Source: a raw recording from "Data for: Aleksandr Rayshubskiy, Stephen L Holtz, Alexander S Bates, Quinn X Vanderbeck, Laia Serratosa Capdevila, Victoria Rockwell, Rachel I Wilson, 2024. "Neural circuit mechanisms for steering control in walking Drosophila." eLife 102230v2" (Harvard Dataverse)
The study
The paper concerns steering control in walking Drosophila. This deposit holds 177 trials of two-photon central complex imaging from four experimental and four control flies. Labels suggest GCaMP6f in E-PG compass neurons, with pump puffs (presumably ATP) meant to activate P-EN1 neurons through the channel P2X2; all of this is inferred.

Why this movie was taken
It is one of many trials, from a control fly inferred to carry P2X2 without the P-EN1 driver, tethered on a ball (inferred). Top: green is channel 1 (inferred GCaMP6f), magenta the red detector (source unknown). Bottom: green dF/F of the same field, black-red-yellow-white for 0 to 2.1, relative to each pixel's 20th percentile. There are 250 frames, 0.2421 s each, covering 60.5 s. Inferred puffs: 2.9, 8.3, 12.1, 16.4, 20.5, 31.9, 40.3, 51.4 s. Each frame averages 3 volumes of 16 planes (nominal 4 µm step), so depths overlap. Smoothed, no motion correction: brain movement can change dF/F, and mottling may be noise. Neuropil, orientation, pixel size, and puff substance, dose and site are not recorded; walking is not shown.

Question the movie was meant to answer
Does the green signal change in level or position during the trial, and is any change related to the puff times in a fly without the P-EN1 driver?

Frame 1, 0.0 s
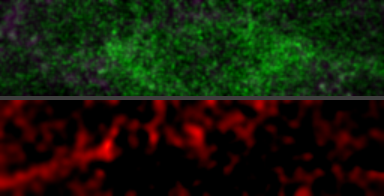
The inferred subject is the fly's compass. E-PG neurons have dendrites in the ellipsoid body and axons in the protocerebral bridge. In other work, recurrent excitation and broad inhibition confine their activity to one "bump" around the ellipsoid body, repeated in each half of the bridge, that tracks heading. P-EN1 neurons receive E-PG input in the bridge and project back to the ellipsoid body with a one-wedge offset, so when a turn excites one side more, they push the bump around. ATP opens P2X2, a cation channel, and would depolarize P-EN1 cells that express it. This fly presumably lacks the driver, so puffs should not recruit P-EN1 through P2X2, although the bump could still move as the fly turns.

Before the first puff, the neurons show no clear, compact bump. GCaMP6f fills two diffuse lobes flanking a dimmer centre, perhaps two sides of one neuropil, though the structure is not identified. These lobes sit mostly near their own baseline in dF/F, so their brightness probably reflects reporter density and resting calcium. Modest elevation lies mainly in a band extending outward from beneath one lobe, with patches between the lobes. That could be weak activity, but a small brain shift or noise over dim tissue could also produce it.

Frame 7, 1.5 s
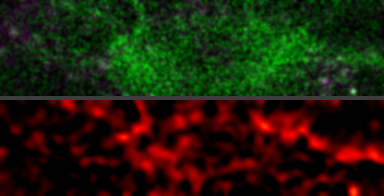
Before any puff, the compass neurons' signal rises modestly and redistributes across both sides, but this is not a clean bump travelling between wedges. The band beneath the first lobe is gone within one frame (0.2 s). From about 0.5 s a stronger one builds along the opposite lobe's upper, outer edge and out along the strand beyond it, and it persists. The first lobe also brightens diffusely by 1.2 s, together with a thin process above it.

Calcium entering active E-PG neurites could produce this gradual, sustained rise. However, the sharpest gains follow edges and thin strands, and a compact spot near the outer strand appears in both detectors by 0.5 s, as if tissue had shifted into view. A small brain movement therefore probably contributes, and it now seems the likelier cause of the first band too. The diffuse rise inside the first lobe is harder to attribute to edge motion alone, so some spontaneous activity remains possible. P2X2 stimulation cannot explain any of it.

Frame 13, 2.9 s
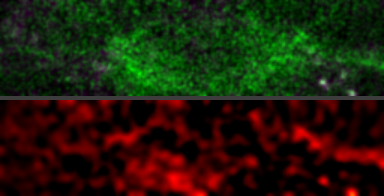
The opposite lobe's edge and strand probably did not hold a sustained rise in compass-neuron activity. Their elevation, which I called persistent, survives to 1.7 s, collapses in one frame by 1.9 s, and partly returns along the same line from 2.4 to 2.9 s. GCaMP6f can dim quickly as calcium is cleared, but the compact spot seen in both detectors fades and slips toward the field edge at 1.9–2.2 s, then reappears as the edge recovers. That shared loss and return favours brain movement over E-PG neurites falling silent and firing again together.

The lower first lobe, extending toward the centre, is a better candidate for activity. It brightens diffusely in raw signal and dF/F by 2.9 s, so calcium may be rising there, though movement could contribute. Hints of this appear at 2.7 s, and 2.9 s is the inferred puff time itself, so this frame cannot show a puff response.

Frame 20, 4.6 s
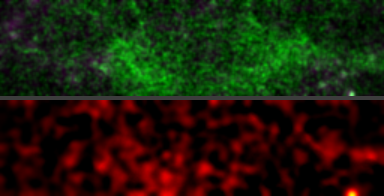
The compass neurons show no clear puff-linked response, although one local rise peaks after the inferred 2.9 s puff. The first lobe's diffuse elevation, already growing by 2.7 s, weakens by 3.4 s. Its lower part then brightens sharply by 3.9 s, to about 55% above baseline, stays high but narrower at 4.1 s, fades at 4.4 s and is nearly lost in the mottle by 4.6 s.

Calcium in a local group of E-PG neurites could rise and clear at this speed, and the opposite lobe shows no matching rise. At 3.9–4.1 s the spots seen in both detectors and the outer strand shift toward the lower field edge, so the brain moves too. That displacement probably dims the thin strand, but it cannot explain the lobe: the lobe is so smooth that a sideways shift of this size would change its brightness by only a few percent. A change in depth is not excluded, but real activity is now the better reading. The rise peaks about 1 s after the puff, which argues against a direct puff effect, while a fly turning or struggling could produce both the movement and the compass activity. No bump has crossed to the opposite lobe.

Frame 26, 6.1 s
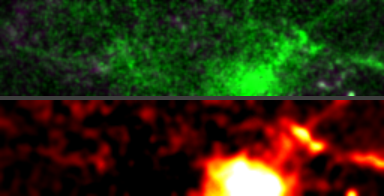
The compass neurons now show a strong local activation, a compact calcium rise resembling a bump. Only weak patches lie between the lobes at 4.9 s. The opposite lobe's inner, lower part then lights up at 5.1 s, climbs steeply to exceed the dF/F scale by 5.6 s, and stays high and slightly wider through 6.1 s. Movement cannot easily explain this: the two-detector spot fades at 5.6–5.8 s and returns by 6.1 s while GCaMP6f stays bright.

The centre of activity moves from the first lobe at 4.6 s, through the weak patches between the lobes at 4.9 s, to the inner side of the opposite lobe at 5.1 s and then slightly outward. One E-PG bump moving between neighbouring wedges would look like this, although it is faint in the middle. Recurrent excitation probably sustains the group once it is active. The first lobe dims to baseline meanwhile, as broad inhibition would predict. The outer edge and strand brighten last, about half a second behind, perhaps as calcium rises in connected neurites, with movement possibly sharpening them.

Onset comes about 2.2 s after the last puff and before the next, so the timing favours spontaneous or turn-related activity.

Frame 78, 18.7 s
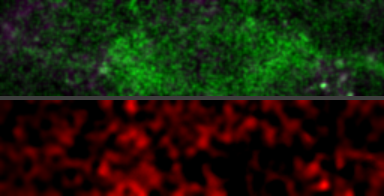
The compass neurons repeat the opposite-lobe activation twice more, and in between the activity crosses to the first lobe and back, as a single bump would. The event seen at 6.1 s ends by 7.5 s, and E-PG neurites stay quiet through the 8.3 s puff until 10.4 s. The inner, lower part of the opposite lobe then rises steeply, exceeding the dF/F scale by about 11 s while the first lobe falls to baseline.

From 11.9 s this activity weakens and slides inward: it lies largely between the lobes at 12.1–12.9 s and reaches the inner first lobe, weaker, at 13.4–13.6 s. It then returns through the middle at 14.1 s to the opposite lobe, which peaks again at 15.3 s, spreads back toward the first lobe at 15.6–15.8 s, and fades by 16.5 s. The passage persists after brain displacement is allowed for. A back-and-forth shift in the fly's heading signal would explain it, with recurrent excitation holding the group together and broad inhibition quieting the other side; walking is not shown. By 18.7 s both lobes are weak.

The puffs do not explain the sequence simply. The rises begin 2.1–2.4 s after the 8.3 and 12.1 s puffs, the inward slide starts just before the 12.1 s puff, and the last decline is under way before the 16.4 s puff. No sustained response follows that puff, as expected without P2X2 in P-EN1.

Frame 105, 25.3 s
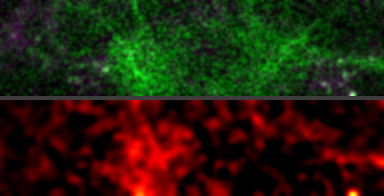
The compass neurons re-form the strong local calcium rise in the same inner, lower part of the opposite lobe, and the activity then travels back to the first lobe. The first lobe is raised at 19.9–20.2 s and fades as weak activity appears nearer the centre at 20.7 s. The opposite lobe jumps fourfold in dF/F within one frame, at 20.9 s, and exceeds the scale by 21.1 s while the first lobe sits at baseline. From 22.4 s the activity slides inward, lies between the lobes at 22.8 s, and reaches the first lobe by 23.6 s, a crossing of just over 1 s.

This handover favours one E-PG bump moving between neighbouring wedges, with recurrent excitation sustaining it and broad inhibition quieting the rest. Movement cannot explain it: the two-detector spot sits similarly at 20.9 and 23.1 s, yet only the earlier time shows the opposite lobe active.

The steep rise comes within half a second of the 20.5 s puff, but the first lobe had begun to fade, and weak opposite-lobe calcium to grow, at or slightly before it. The puff may have hastened a shift already under way through a turn or startle, or through leaky P2X2 expression; coincidence is as likely.

After a lull at 24.3 s, the first lobe is again moderately and diffusely active at 25.3 s.

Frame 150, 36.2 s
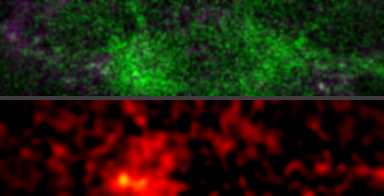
The compass neurons activate strongly in the opposite lobe twice, at 27–29 s and 33–35 s, with a quiet spell between, and the first lobe follows the second event. The first lobe is moderately raised until 26.2 s, activity between the lobes rises at 26.7 s, and the opposite lobe then climbs to exceed the dF/F scale by 27.5 s as the first lobe falls to baseline. This again looks like a bump passing from the first lobe. It is gone by 29.2 s.

E-PG neurites then show only weak, scattered calcium to 33.0 s. The first lobe rises for one frame just after the 31.9 s puff, as the brain shifts, and shows no lasting response. The opposite lobe activates from 33.3 s, less strongly than before, peaks near 34.5 s with slight widening toward the centre, and is gone by 35.5 s. By 35.7–36.2 s the first lobe's lower part is moderately active. Any passage between lobes is faint this time.

Four of the six strong opposite-lobe rises so far (5.1, 10.4, 14.6 and 33.3 s) began about 1.4–2.4 s after a puff, but the 26.7 s rise began 6 s after one. This could be chance; a startle-driven turn is more plausible than direct P2X2 excitation, which should act faster.

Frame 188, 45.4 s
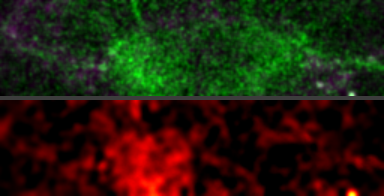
The compass neurons again alternate between lobes: E-PG neurites in the opposite lobe's inner, lower part become strongly active, then fall quiet, and the first lobe later takes over at a lower level. The event starts on the inner side of the lobe, next to the centre, at 38.9 s, shifts slightly outward and peaks at 39.8 s while the first lobe sits near baseline. Its lobe-wide rise is only about 60% of that at 6.1 s, so fewer neurites are active or each carries less calcium. It weakens and widens toward the centre by 40.8 s and is gone by 41.5 s. The two-detector spot sits similarly at 40.8 and 42.3 s, so movement alone does not explain the loss.

The 40.3 s puff did not start this event, which began nearly 7 s after the 31.9 s puff. The decline begins just before the 40.3 s puff, and similar events ended without one.

The first lobe then shows weak, unsteady calcium before a broader rise at 44.9–45.4 s, probably renewed activity after inhibition eased. Its thin upper process brightens too, so a depth shift may contribute. No bump is clearly seen crossing the middle as the opposite lobe fades.

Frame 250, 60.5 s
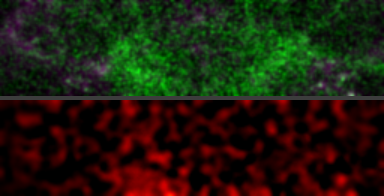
The compass neurons switch from the first lobe to the opposite lobe once more, and about 8 s later the first lobe has its own strong activation. The first lobe fades at 45.7 s as the opposite lobe's inner, lower part rises, at about the strength of the previous event; that lasts to 47.4 s. A faint, brief rise returns there at 49.3–49.8 s, then both lobes stay weak through the 51.4 s puff, which brings no visible response within 2 s.

The first lobe is weakly active at 54.4 s, and at 55.2 s faint calcium lies between the lobes. One frame later activity fills the centre and the first lobe's lower part, peaks at 55.6–55.9 s near the top of the dF/F range, and settles outward into the lobe while most of the opposite lobe stays near baseline. This mirrors the earlier events and suggests a bump entering through the middle, with broad inhibition keeping the other side quiet. The two-detector spot leaves view at the peak, but a sideways shift would change this smooth lobe by only a few percent. Activity falls by 56.6 s, nears baseline at 59.0 s, rises moderately at 59.8 s and fades again by 60.5 s.

This rise begins almost 4 s after the last puff. Overall, activity changes in level and side without a consistent puff-locked pattern, as expected without P2X2 in P-EN1.

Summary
In other work, recurrent excitation and broad inhibition confine E-PG activity to one bump that tracks heading, and P-EN1 neurons push the bump around when the fly turns (PMC5440168). This fly presumably lacks the P-EN1 driver, so ATP should not drive its P-EN1 neurons directly.

Early GCaMP6f changes were weak, and those along thin edges and strands followed brain movement. The opposite lobe's inner, lower part then rose strongly eight times, with onsets near 5.1, 10.4, 14.6, 20.7, 26.7, 33.3, 38.8 and 45.8 s, each lasting about 1.7–2.7 s.

The first lobe fell to or near baseline during most of these events and brightened between several of them, most strongly at 55.6 s. In the clearest cases the activity passed through the region between the lobes: outward to the first lobe and back at 11.9–15.3 s, and to the first lobe again at 22.4–23.6 s. This looks like one bump moving. By 60.5 s only modest first-lobe activity remained.

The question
The signal clearly changes in level and position. Sideways brain movement is too small to explain the lobe events, since it would change the lobes by only a few percent. Neither feature is locked to the puffs. Changes in the first second after puffs are no larger than at shifted times. Four rises begin 1.4–2.4 s after a puff, but those at 26.7, 38.8 and 45.8 s begin 5–7 s after the latest one, the 20.7 s shift had started by its puff, and nothing follows the 51.4 s puff for more than 3 s. The apparent 2 s delay is marginal here and absent in two other puffed trials of this fly. By contrast, in one trial from a fly inferred to carry P2X2 in P-EN1, activity in the lobe being driven collapses within about 0.6 s of each of five puffs and calcium appears elsewhere along the lower edge. The pattern here therefore needs no puff, as expected without P2X2 in P-EN1. A delayed startle or turn remains possible, and walking is not shown.

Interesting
1. E-PG neurites in one region activate quasi-rhythmically, every 4–7 s, until about 48 s. Two other trials of this fly recur every 5–6 s, with activity often sweeping from the opposite lobe through the centre to the first lobe. Steady turning, at roughly 60° per second if each cycle is one rotation, could do this. In this trial the centre is crossed in both directions, so back-and-forth turning must contribute. The recurrence is clear, its cause is not. Test: align bump position with ball rotation, and compare trials without puffs.

2. The lobes tend to alternate, and the visible crossings favour one bump leaving one sector for the next over two separate sources that merely inhibit each other. Confidence is moderate, because some switches show no clear crossing and the rest of the route may lie outside the field. Test: image the whole neuropil with motion correction, then silence candidate inhibitory neurons such as Δ7 or ring neurons; which of these supplies the broad inhibition is debated (PMC10353971).

3. Events in the opposite lobe are mostly weaker after about 30 s and stop after 48 s apart from a faint one near 49.5 s, yet the first lobe peaks at 55.6 s. Resting brightness of both lobes stays within about 10%, so bleaching is unlikely. The fly may have changed heading or behaviour, or the bump may be passing at another depth. Confidence is low. Test: record a stable structural marker and walking together.

